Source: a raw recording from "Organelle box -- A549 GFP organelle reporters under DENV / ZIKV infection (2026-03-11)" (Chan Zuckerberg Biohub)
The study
Live A549 human lung adenocarcinoma cells, each well carrying one of six GFP-tagged organelle markers, were imaged in 3D every 6 h on a spinning-disk confocal: two uninfected wells, one with Dengue virus and one with Zika virus per marker.

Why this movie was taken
It is one of 9 fields from Zika well D1 with this marker, part of a collection for comparing organelles across conditions; it was not chosen for what it shows. Left: GFP-tagged MAP1LC3B, a marker for autophagosomes, as a maximum projection that may not span the whole cell depth (gamma 0.7, fixed contrast; the brightest parts can saturate). Right: label-free phase, one plane. No channel reports which cells are infected. Four frames, at 0, 6, 12 and 18 h after the first; filming began a few hours after virus was added, exact delay and dose not given. 0.353 µm per pixel. Cells can move, divide or detach unseen between frames. No correction for bleaching, drift or focus was added. Fields of one well may overlap and are not independent replicates.

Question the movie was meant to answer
In a Zika-exposed well, do the GFP-MAP1LC3B pattern and the cells' number, shape or arrangement change over 18 h, and if so how, compared with uninfected wells?

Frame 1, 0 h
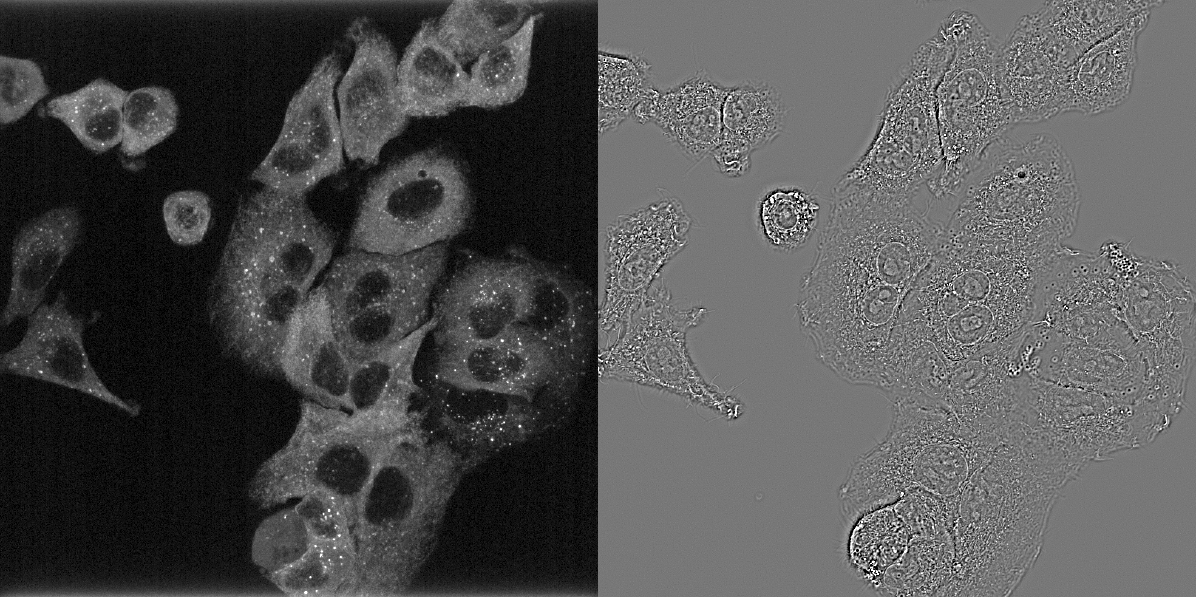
These A549 lung epithelial cells carry GFP-MAP1LC3B, which reports autophagy by where it sits. Unlipidated LC3 is spread through the cytosol; when a cell builds autophagosomes, LC3 is conjugated to phosphatidylethanolamine on their membranes and gathers into puncta, which normally disappear as lysosomes fuse with them and degrade the contents. Puncta therefore count a balance: more can mean faster formation or slower clearance. In other work, Zika virus replicates on remodelled ER and its proteins perturb autophagy, so the experiment asks whether this balance, and the cells' survival and shape, shift over 18 h.

At this point most cells look healthy, spread flat in a cohesive island with smaller groups nearby. LC3 is mainly diffuse and largely excluded from nuclei, but autophagic load already differs between neighbours: some large cells hold many puncta, often near the nucleus and a few apparently ring-like, while others are nearly smooth. Several cells seem to contain two nuclei. Two cells are rounded: the one in the island's lower part has even LC3 with no clear nuclear void, possibly mitosis, whereas the isolated one keeps a darker centre and may be poorly attached or stressed. With virus already present and infected cells unmarked, this is no uninfected baseline; puncta may simply be basal autophagy.

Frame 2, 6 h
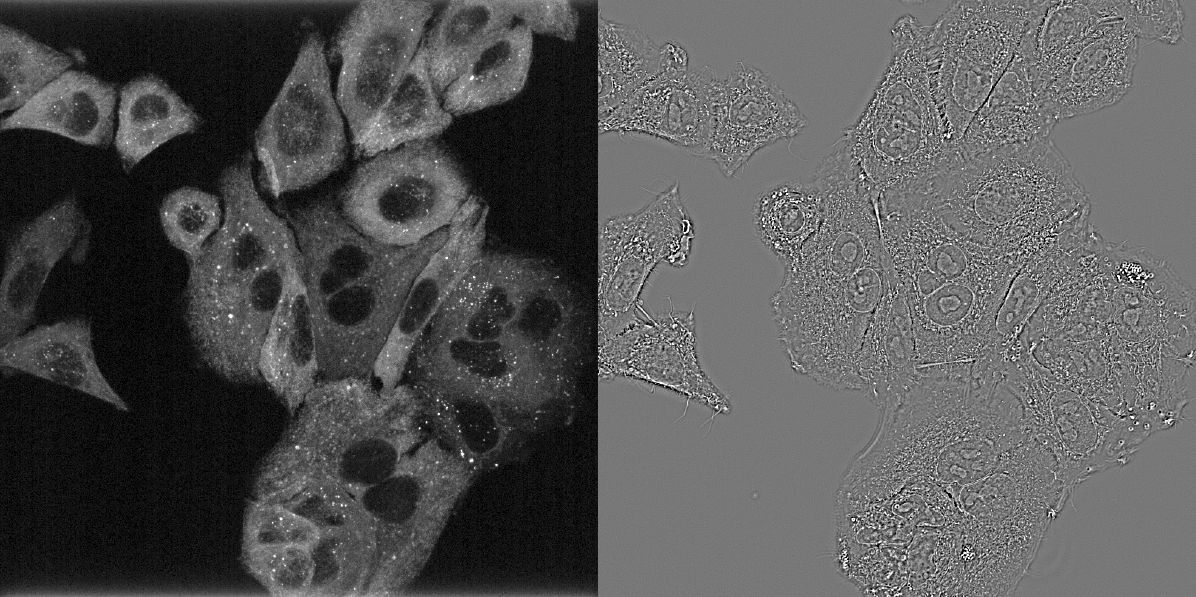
The cells spend this interval migrating and respreading, while autophagy shows no common shift. The clearest rearrangement is in the mid-island. Two brighter neighbours that sat side by side have apparently moved apart and become spindle-shaped, and the large binucleate cell has spread between them. It holds clearly fewer bright puncta and its LC3 looks smoother and a little dimmer, so clearance has probably outpaced formation, although a thinner cell would also look dimmer.

Autophagic load still differs from cell to cell. The group of large, overlapping cells at the island's edge keeps its clusters of puncta. The oval cell has about as many as before, several now seen over its nucleus, above or below it in the projection, and it loses its LC3-free vacuole.

The isolated round cell persists, broader and with a clear nucleus, and now touches its neighbour. It is attached well enough to stay, but why it does not flatten is open. The lower rounded cell is gone; two small LC3-bright cells occupy its place, as expected if it was in mitosis and divided. At least one holds more than one LC3-free compartment, and phase outlines there resemble nuclear envelopes, so its nucleus may be lobed or split. No obvious cell death appears, and nothing here identifies a Zika effect.

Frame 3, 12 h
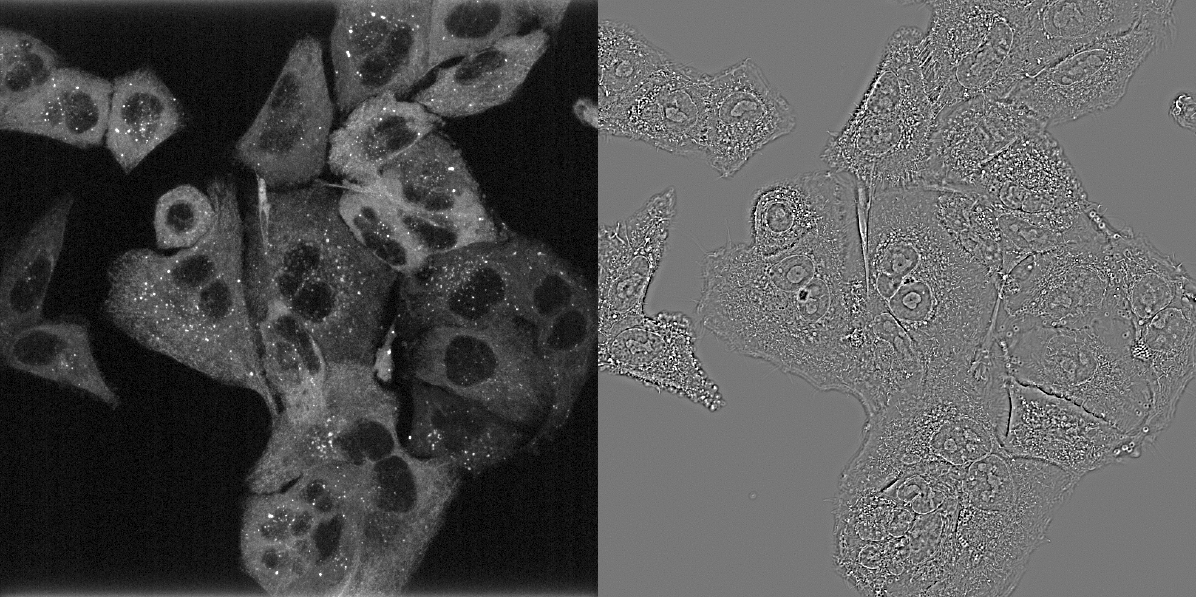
Autophagosome load rises in several cells, though not across the field. The large central cell, smooth at 6 h, now carries about three times the density of bright LC3 puncta, many around its nuclei; its binucleate neighbour and the small group at upper left also look more punctate, while the large cells at the island's right edge thin out. Faster formation or slower lysosomal clearance would both raise puncta, and thickness or focus could contribute. Opposite changes in neighbours look more like basal variation than one response to Zika.

The island also reorganises. Several smaller, brighter cells and one thick, granular, LC3-dim cell crowd where the oval cell lay, probably through inward migration and perhaps division. The right spindle cell has left its place; the LC3-bright sliver there lies on a strand leading to the crowd, so it is probably the trailing tail. At the right edge two adjacent nuclei lie where one did, compatible with division.

The LC3-poor cell at the lower right edge has pulled in its margins and thickened into a granular triangle without a clear nucleus, a sign of early rounding or stress. At the island's bottom the LC3-free compartments multiply, several now outlined like nuclei in phase; a crowd cell has several too.

The round cell keeps an intact nucleus after 12 h, which argues against prolonged mitosis. No death is evident, though a small rounded cell appears at the field's edge.

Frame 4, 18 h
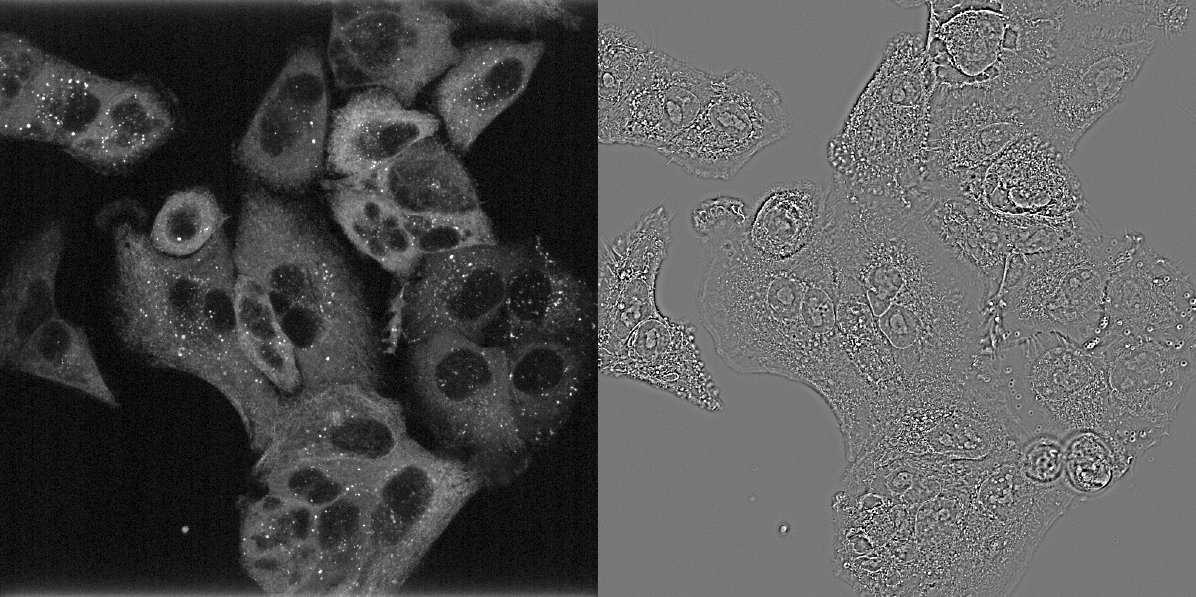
Autophagosome load shifts again, in opposite directions in different cells. The large central cell loses about half its density of bright puncta, keeping a cluster beside its nuclei, and the cell below loses its dense juxtanuclear cluster. The large cells at the right edge gain puncta, and the upper-left group keeps prominent ones. This looks more like cell-by-cell balance between formation and clearance than a progressive block, although thickness and focus also matter.

The main shape change is rounding. Where the LC3-poor cell had already thickened, two touching round bodies of unequal size now sit, almost invisible for LC3. They could be daughters, or cells rounding up to die; low expression, lost cytosol or position above the projection could explain the weak signal. Two further cells, the thick one in the mid-island crowd and one at the island's top, are now rounded, LC3-dim and without a distinct nuclear void, bordered by neighbouring cytoplasm. Mitotic rounding, sitting on or inside a neighbour, or stress would all fit.

The LC3-bright sliver persists, ragged, without a nucleus and still on a strand to the crowd, supporting a retraction remnant; a similar sliver beside the left spindle cell has gone. The round cell still has a nucleus and now tapers on one side. Most cells remain attached, with no widespread death, and nothing in the field assigns these changes to Zika.

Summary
GFP-MAP1LC3B sits diffusely in the cytosol until cells conjugate it to autophagosome membranes, where it forms puncta that lysosomes normally clear. Punctum number therefore reflects the balance between formation and clearance.

At 0 h these A549 cells form a cohesive island with smaller groups nearby, and autophagic load already differs between neighbours. By 6 h cells have migrated and respread; two brighter mid-island cells become spindle-shaped, the large binucleate cell spreads between them and loses puncta, and a rounded cell is replaced by two small ones, probably by division. At 12 h the large cell and several others carry more puncta while cells at the right edge carry fewer, and smaller cells crowd where the oval cell lay. By 18 h the large cell has lost about half of them again, the right edge regains its own, and the upper-left group keeps its load.

Such reversals suggest that each cell adjusts its own balance, though thickness and focus contribute. The island stays largely attached, but an LC3-poor cell that thickened by 12 h is replaced by two unequal rounded bodies, and two other cells round up by 18 h.

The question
Partly. The LC3 pattern changes unevenly from cell to cell, with no sustained, field-wide accumulation: punctum density was about 35 per 1000 µm² at 0 h and 31 at 18 h. Four fields from the two uninfected wells ran from 26-36 to 17-30, and a second Zika field from 20 to 18, so LC3 gives no clear Zika signature (absolute counts depend on the detection threshold).

Cell arrangement differs more. Cells covered about 61% of this field at 0 h and 72% at 18 h, with most of the gain before 12 h; the second Zika field went from 64 to 72% and also stalled. The uninfected fields kept filling, two from about 37 to 60% and two from 56 to 85-88%. Slower spreading, division or immigration, or more loss, could explain this, and Zika is a candidate, but wells differed at the start and only two Zika fields, from one well, were compared. That second field also contains blebbing, probably dying cells by 12 h; this one does not. In other work on Zika-infected A549 cells, electrical impedance fell from about 24 h after infection as cells rounded, later at lower doses (PMC9431523), so most of this movie may precede that. Infected cells are unmarked and filming began after virus was added.

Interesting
1. Several cells hold multiple LC3-free compartments: at the island's bottom from 6 h, after a rounded cell probably divided there, and in the mid-island crowd from 12 h. Phase outlines around several make lobed nuclei or micronuclei likelier than vacuoles, which Zika induces in some other cells (PMC6971992). Uninfected cells show similar compartments, so they are not specific to Zika. Compartments: fairly sure; identity: unsure. Test with a DNA dye, viral antigen staining and frames every 10 min.

2. Rounding gathers at the end: at 18 h two unequal LC3-dark bodies and two LC3-dim cells bordered by neighbouring cytoplasm. In an uninfected field a touching rounded pair is nearly equal and keeps even LC3, as expected after division, so the unequal pair here may be something else. Rounding: fairly sure; cause: unknown. Test with the full z-stack, a DNA dye and a viability dye.

3. One cell stays round with an intact nucleus for 18 h, even after touching a spread neighbour by 6 h. It may have an adhesion defect or be perched on that neighbour. Persistence: likely; cause: unknown. Test with the full z-stack and focal-adhesion staining.

4. An LC3-bright sliver without a visible nucleus persists at 12 and 18 h where a spindle cell lay, on a strand to the crowd. It is probably that cell's retraction tail, not yet shed. Moderately sure. Test with a membrane dye and faster imaging.

